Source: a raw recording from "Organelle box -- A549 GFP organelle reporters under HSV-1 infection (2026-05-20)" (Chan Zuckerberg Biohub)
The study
Live A549 human lung adenocarcinoma cells, each well carrying one GFP-tagged organelle marker, were left uninfected or infected with mCherry-tagged herpes simplex virus 1 (HSV-1) at MOI 3 and filmed on a spinning-disk confocal.

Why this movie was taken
It is one of 9 uninfected control fields (well D3) for the COG8 marker, for comparison with 16 infected fields (well C3). It was not chosen for what it shows and may be uneventful. Four panels show one field: top left, GFP-COG8 (Golgi apparatus), a maximum projection that may not span the cells' whole depth; top right, label-free phase computed from brightfield, one plane; bottom left, the virus's mCherry channel, one plane; bottom right, Hoechst (DNA), one plane. There are 8 frames, at 0, 3, 6, 9, 12, 15, 18 and 21 h after virus was added to the infected wells; this well is the uninfected control. Scale 0.349 µm per pixel. Cells can move, divide or detach unseen between frames. Fluorescence has fixed contrast with gamma 0.7, and the brightest parts can saturate. Bleaching, drift and focus are uncorrected. Fields of one well may overlap and are not independent replicates.

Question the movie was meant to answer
Without virus, do the Golgi marker, the cells and their nuclei change over 21 h, and if so how?

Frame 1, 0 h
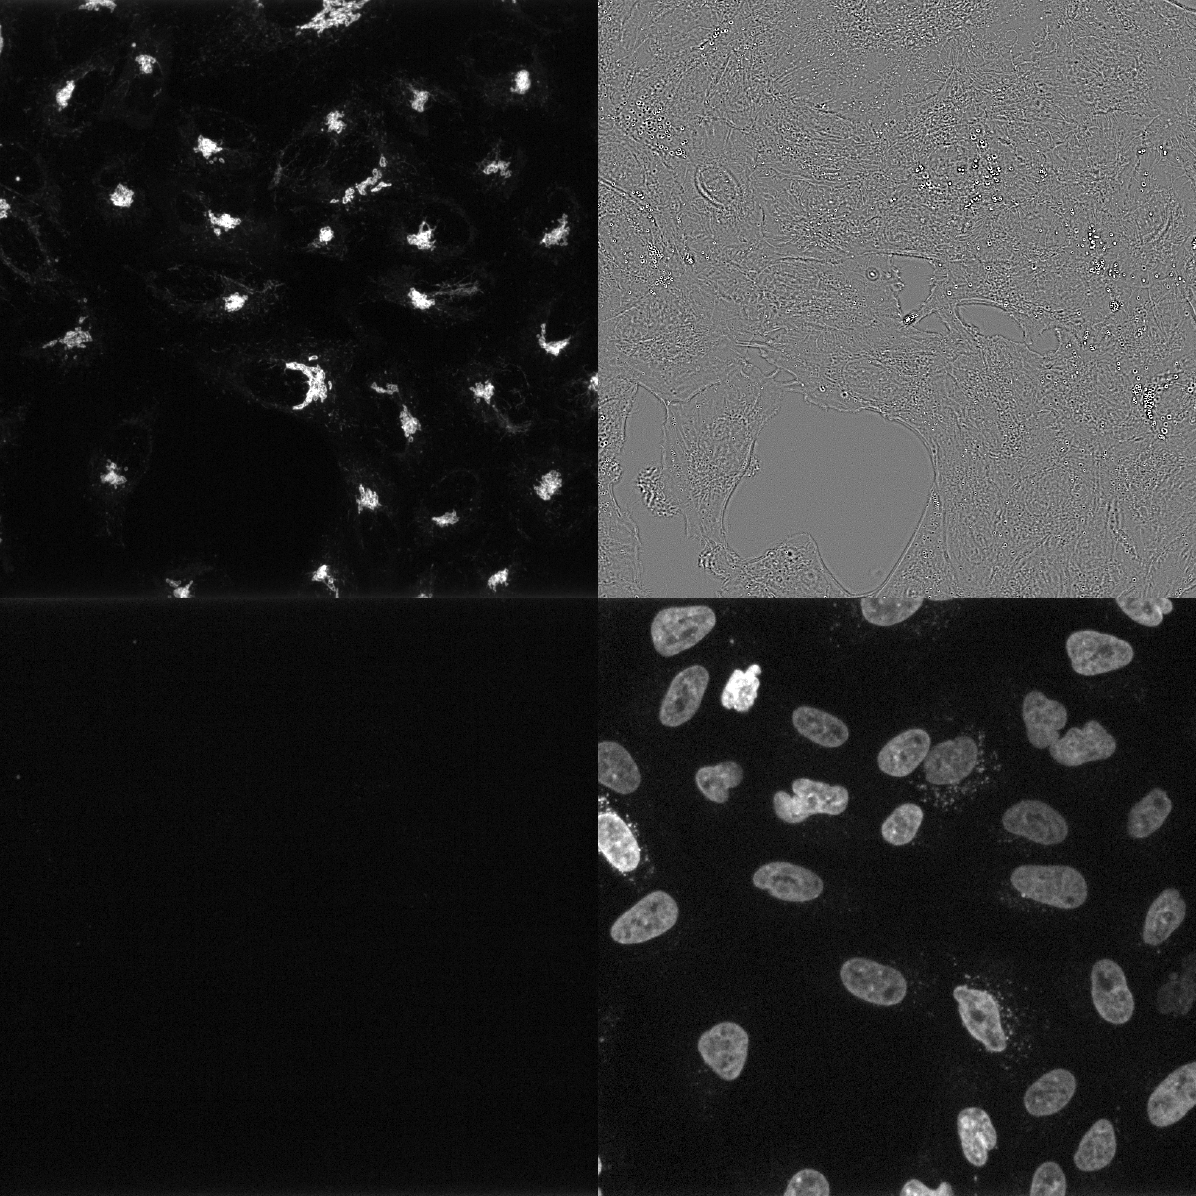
These A549 cells, an epithelial-like lung cancer line, have intact interphase Golgi complexes at the start of filming. COG8 is a subunit of the conserved oligomeric Golgi (COG) complex, which tethers vesicles carrying glycosylation enzymes back between cisternae. In other work, dynein and microtubules gather the Golgi ribbon near the centrosome, and mitosis disperses it. HSV-1 can also fragment it, so this well tests how much Golgi and nuclear shape vary without virus.

In most cells GFP-COG8 is concentrated in one compact cluster beside the nucleus, with a faint cytoplasmic haze that is probably unbound or vesicle-associated protein. A few ribbons are more extended, including one curving around its nucleus and one broken into a chain of pieces, so uninfected Golgi shape already varies. The cells form a nearly continuous sheet whose flat margins border a few open spaces into which they could spread. The mCherry channel is essentially empty, as expected without virus.

Most nuclei are smooth ovals with dark nucleoli, typical of interphase, though several are lobed. One small, intensely Hoechst-bright, irregular nucleus has condensed chromatin, either early mitotic or dying; one frame cannot decide. Hoechst puncta around a few nuclei are perhaps dye in lysosomes, or cytoplasmic DNA.

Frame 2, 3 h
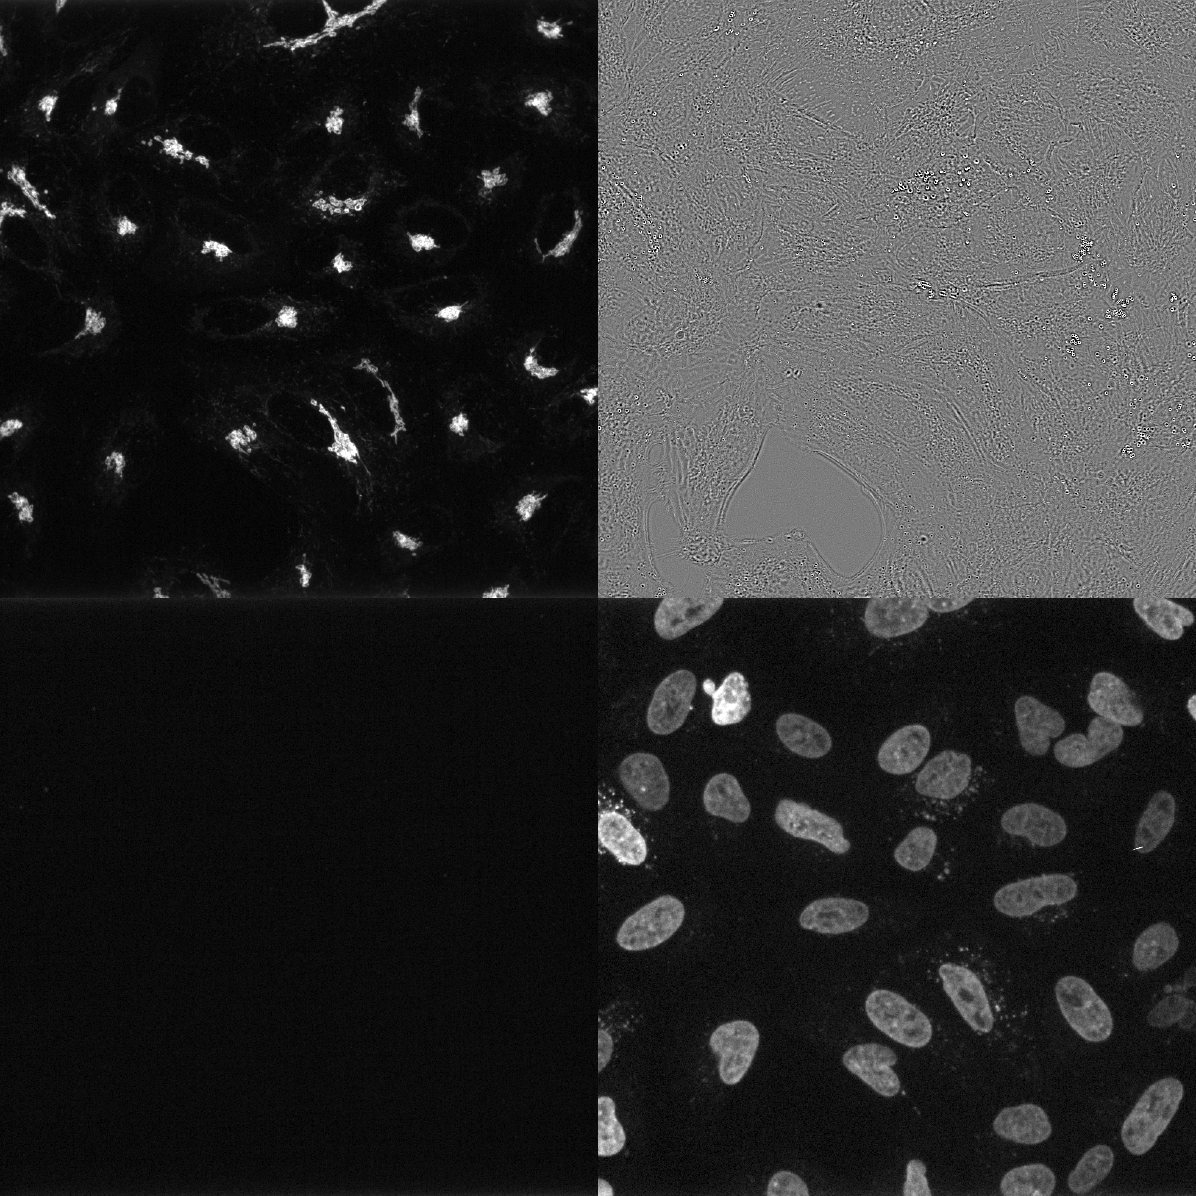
The uninfected cells are migrating and spreading into open space while their Golgi complexes change shape. The two smallest gaps have closed, the largest has shrunk by about half, from roughly 3,200 to 1,500 µm², and a third beside it has narrowed too, with flat cell margins advancing into them. A notched nucleus with its own Golgi now sits beside the large gap; its cell most likely moved in, though three unseen hours leave its origin uncertain.

Most GFP-COG8 clusters remain compact beside their nuclei, but a few have lengthened along the nuclear side. In one cell, two separate pieces are now a long, nearly continuous ribbon about 20 µm in span. Microtubule transport and cell stretching probably cause this remodelling, so an extended Golgi alone would not indicate infection.

Some lobed nuclei have become smoother, perhaps as forces from the cytoskeleton shifted. The Hoechst-bright nucleus remains single, with a small bud and a compact Golgi. Early mitosis therefore now looks unlikely; nuclear damage or slow death remains possible. The mCherry channel stays essentially empty.

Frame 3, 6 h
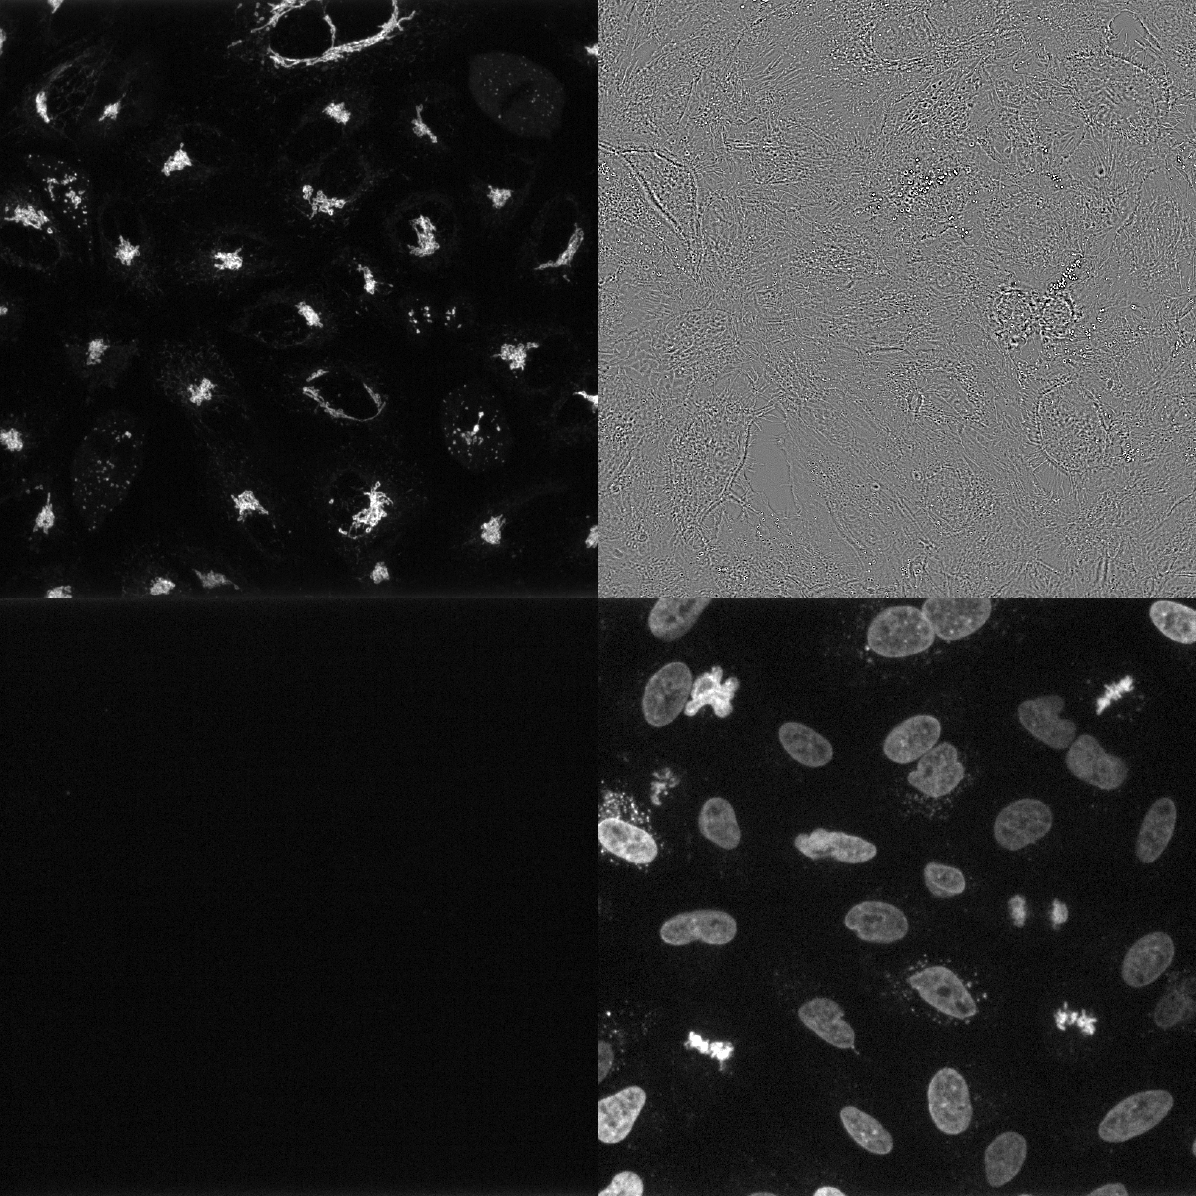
Several uninfected cells have entered mitosis and dispersed their Golgi, something not seen at 3 h. Three have condensed chromosomes aligned in metaphase plates. A fourth, with dimmer, scattered chromosomes, is probably in prometaphase, and a fifth has separated its chromosomes into two daughter sets.

Each probably came from an interphase cell seen at that position at 3 h. Four of those had compact Golgi clusters about 8–10 µm across, but the prometaphase cell started from a ribbon stretched over some 23 µm, so either shape can precede mitosis. GFP-COG8 is now haze and scattered puncta in the metaphase cells, one of which keeps a few larger pieces, while the prometaphase cell still holds clumps near its chromosomes, as expected of an earlier stage. In other work, CDK1 and other mitotic kinases disassemble the ribbon so that both daughters inherit Golgi membrane [PMC9263219]. The late-dividing cell fits: puncta lie around both chromosome sets but no ribbon has reformed.

Neighbouring interphase cells keep compact or stretched ribbons, and one ribbon now encircles its nucleus, so dispersal follows cell-cycle stage. Fragmented COG8 in infected wells must therefore be checked against chromatin.

The Hoechst-bright nucleus has become deeply lobed but keeps a compact Golgi, again arguing against mitosis. Spreading cells have narrowed the large gap to about 300 µm², and mCherry stays essentially empty.

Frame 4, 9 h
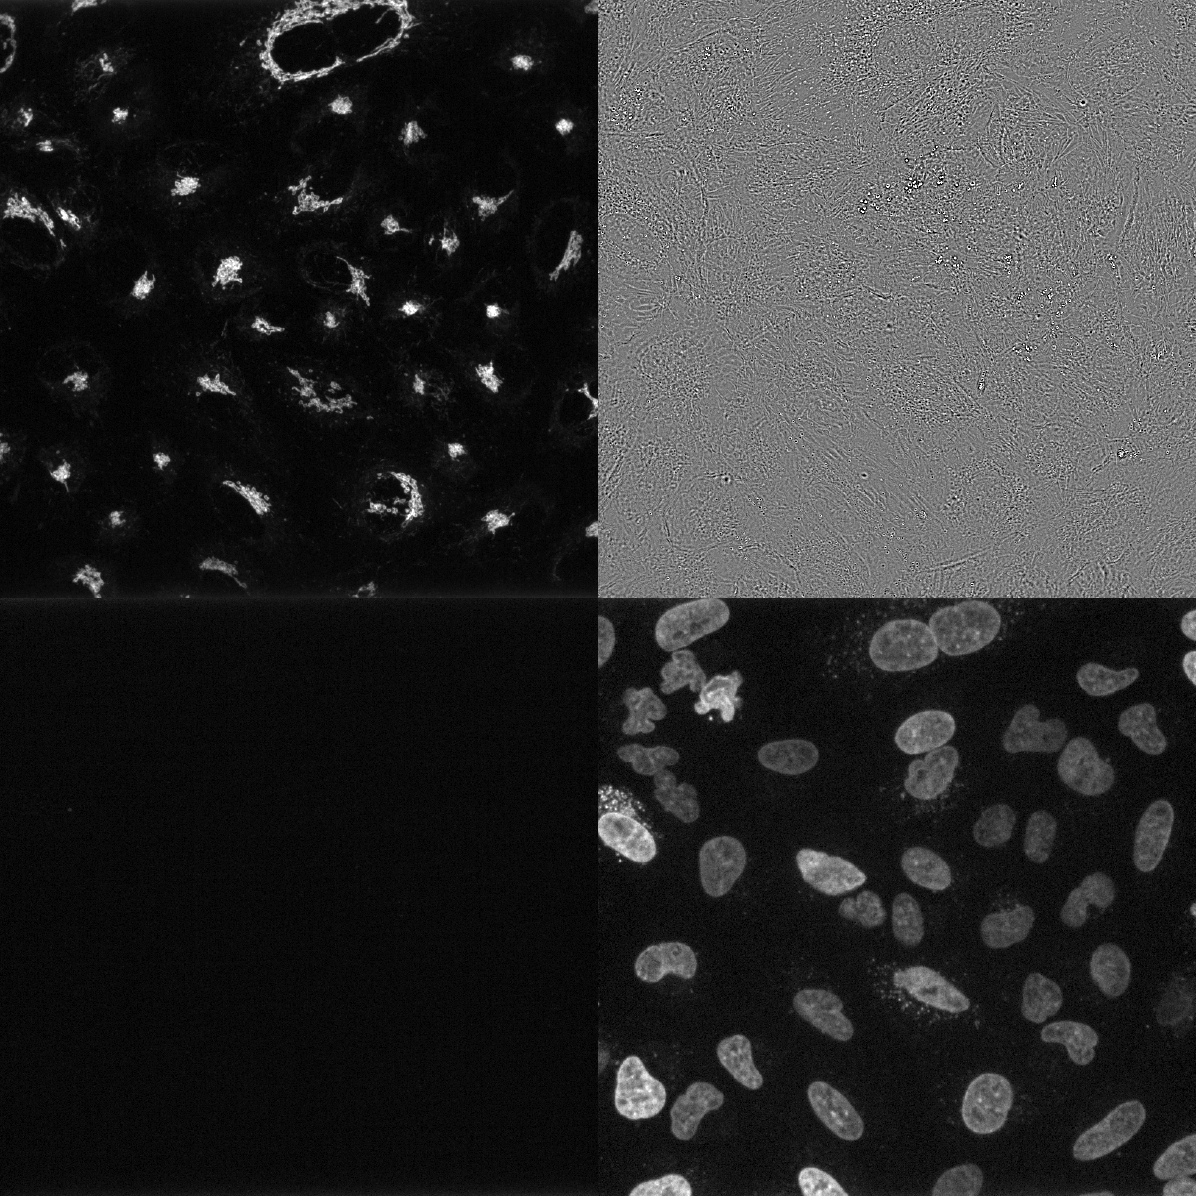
The uninfected cells have finished their divisions and rebuilt compact Golgi complexes. No metaphase plates or separating chromosome sets remain; near each former mitosis lie two small, relatively dim nuclei, most with its own tight GFP-COG8 cluster, and the rounded cells have flattened again. Puncta have therefore regathered within three hours, probably by membrane fusion and dynein transport toward each daughter's centrosome. Three further pairs have replaced oval interphase nuclei, suggesting divisions completed entirely between frames. Several daughters are lobed, perhaps from uneven nuclear reassembly, so notching here need not mean viral damage.

Golgi remodelling also continues without mitosis. The ribbon that encircled one nucleus is now a patchy arc, while in a large, apparently binucleate cell one ribbon encloses both nuclei more completely, perhaps because the cytoplasm is shared.

The Hoechst-bright nucleus stays deeply lobed beside a compact Golgi, so any decline is slow. The last large gap has closed, through spreading and added daughters. The mCherry channel remains essentially empty.

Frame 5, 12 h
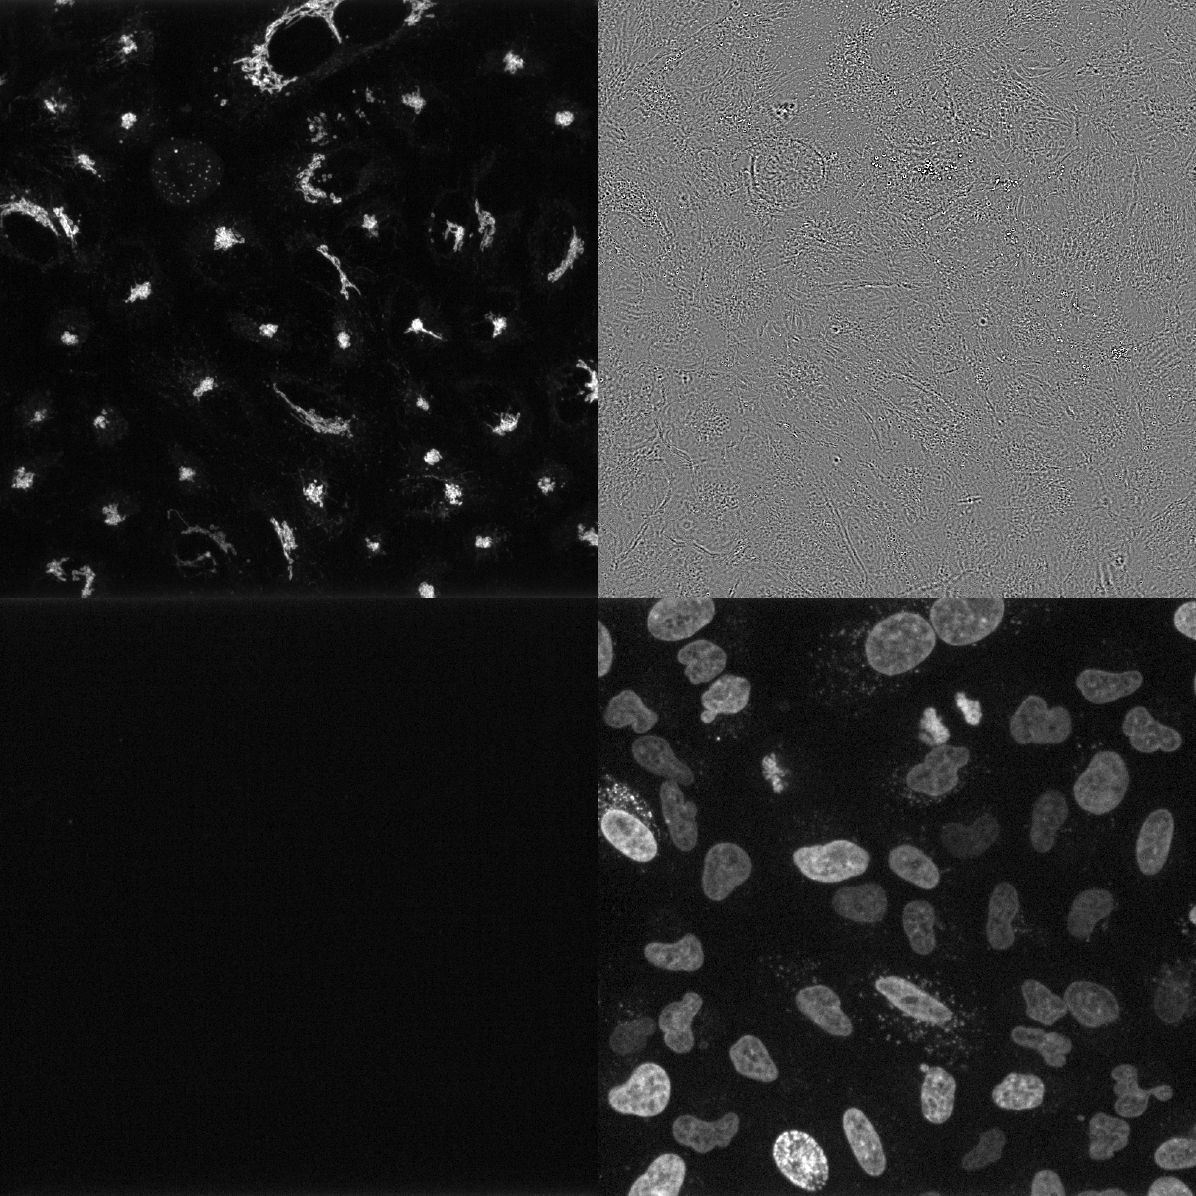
A second group of cells is in mitosis, and Golgi dispersal again follows the chromosomes. None appears to be a daughter of the earlier divisions. One oval interphase nucleus has become a metaphase plate in a rounded cell, and its compact GFP-COG8 cluster is now haze with scattered puncta. A neighbouring cell has separated its chromosomes into two condensed sets with loose Golgi fragments around them.

Two more cells seem to have divided unseen. One had a curved ribbon; two mottled nuclei lie at its site, each with a compact Golgi on its outer side. The other had a long oval nucleus and a compact Golgi; two dim, strongly lobed nuclei have replaced it, each with its own cluster. Another nucleus has coarsely speckled chromatin, possibly prophase. Its ribbon is faint and loosened, but COG8 was already dim there at 9 h, so faintness alone is weak evidence for dispersal.

Nuclear shape is changing both ways. Some lobed daughters have rounded, probably as their envelopes and chromatin expand, while others are still notched or have become more lobed, so there is no general recovery. The Hoechst-bright nucleus is rounder and much dimmer, keeping one bud, so my suggestion of slow decline weakens; its lobing was largely reversible.

The binucleate cell's enclosing ribbon has opened, leaving a strand between its nuclei. The mCherry channel stays essentially empty.

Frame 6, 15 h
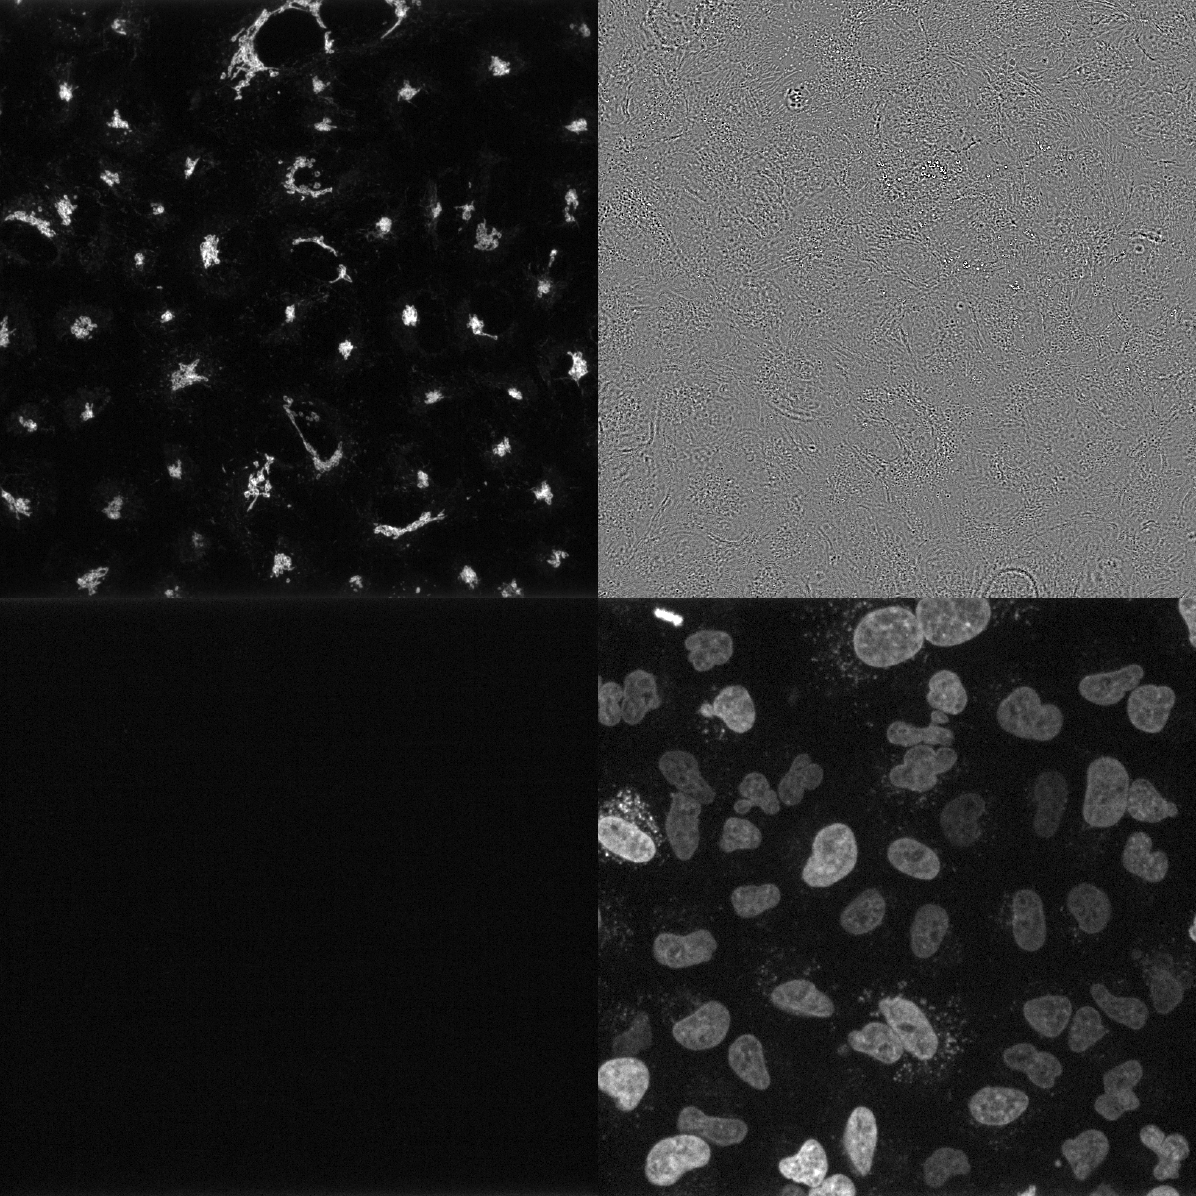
The 12 h mitoses have finished and their Golgi complexes have regathered. In place of the metaphase plate lie small, dim, probable daughter nuclei, and the two condensed sets have become decondensed nuclei. Most now have a compact GFP-COG8 cluster, again within three hours. The speckled nucleus has given way to two bright, adjoining nuclei, supporting prophase. Nearby COG8 is still faint, but that cell was dim before it divided, so low reporter level is likelier than slow regathering. Other oval nuclei, including one with a long ribbon, were probably also replaced by pairs in unseen divisions.

Several daughters are lobed, and a small Hoechst body between the former anaphase sets may be a micronucleus from a lagging chromosome, or just a lobe. Meanwhile another cell has rounded and formed a very bright metaphase plate, with only faint, scattered COG8.

In interphase cells the ribbon changes both ways: one compact cluster, in a probable daughter from an unseen division, has stretched into a strip about 25 µm long, while an elongated one has compacted. The budded nucleus is little changed, and mCherry stays essentially empty.

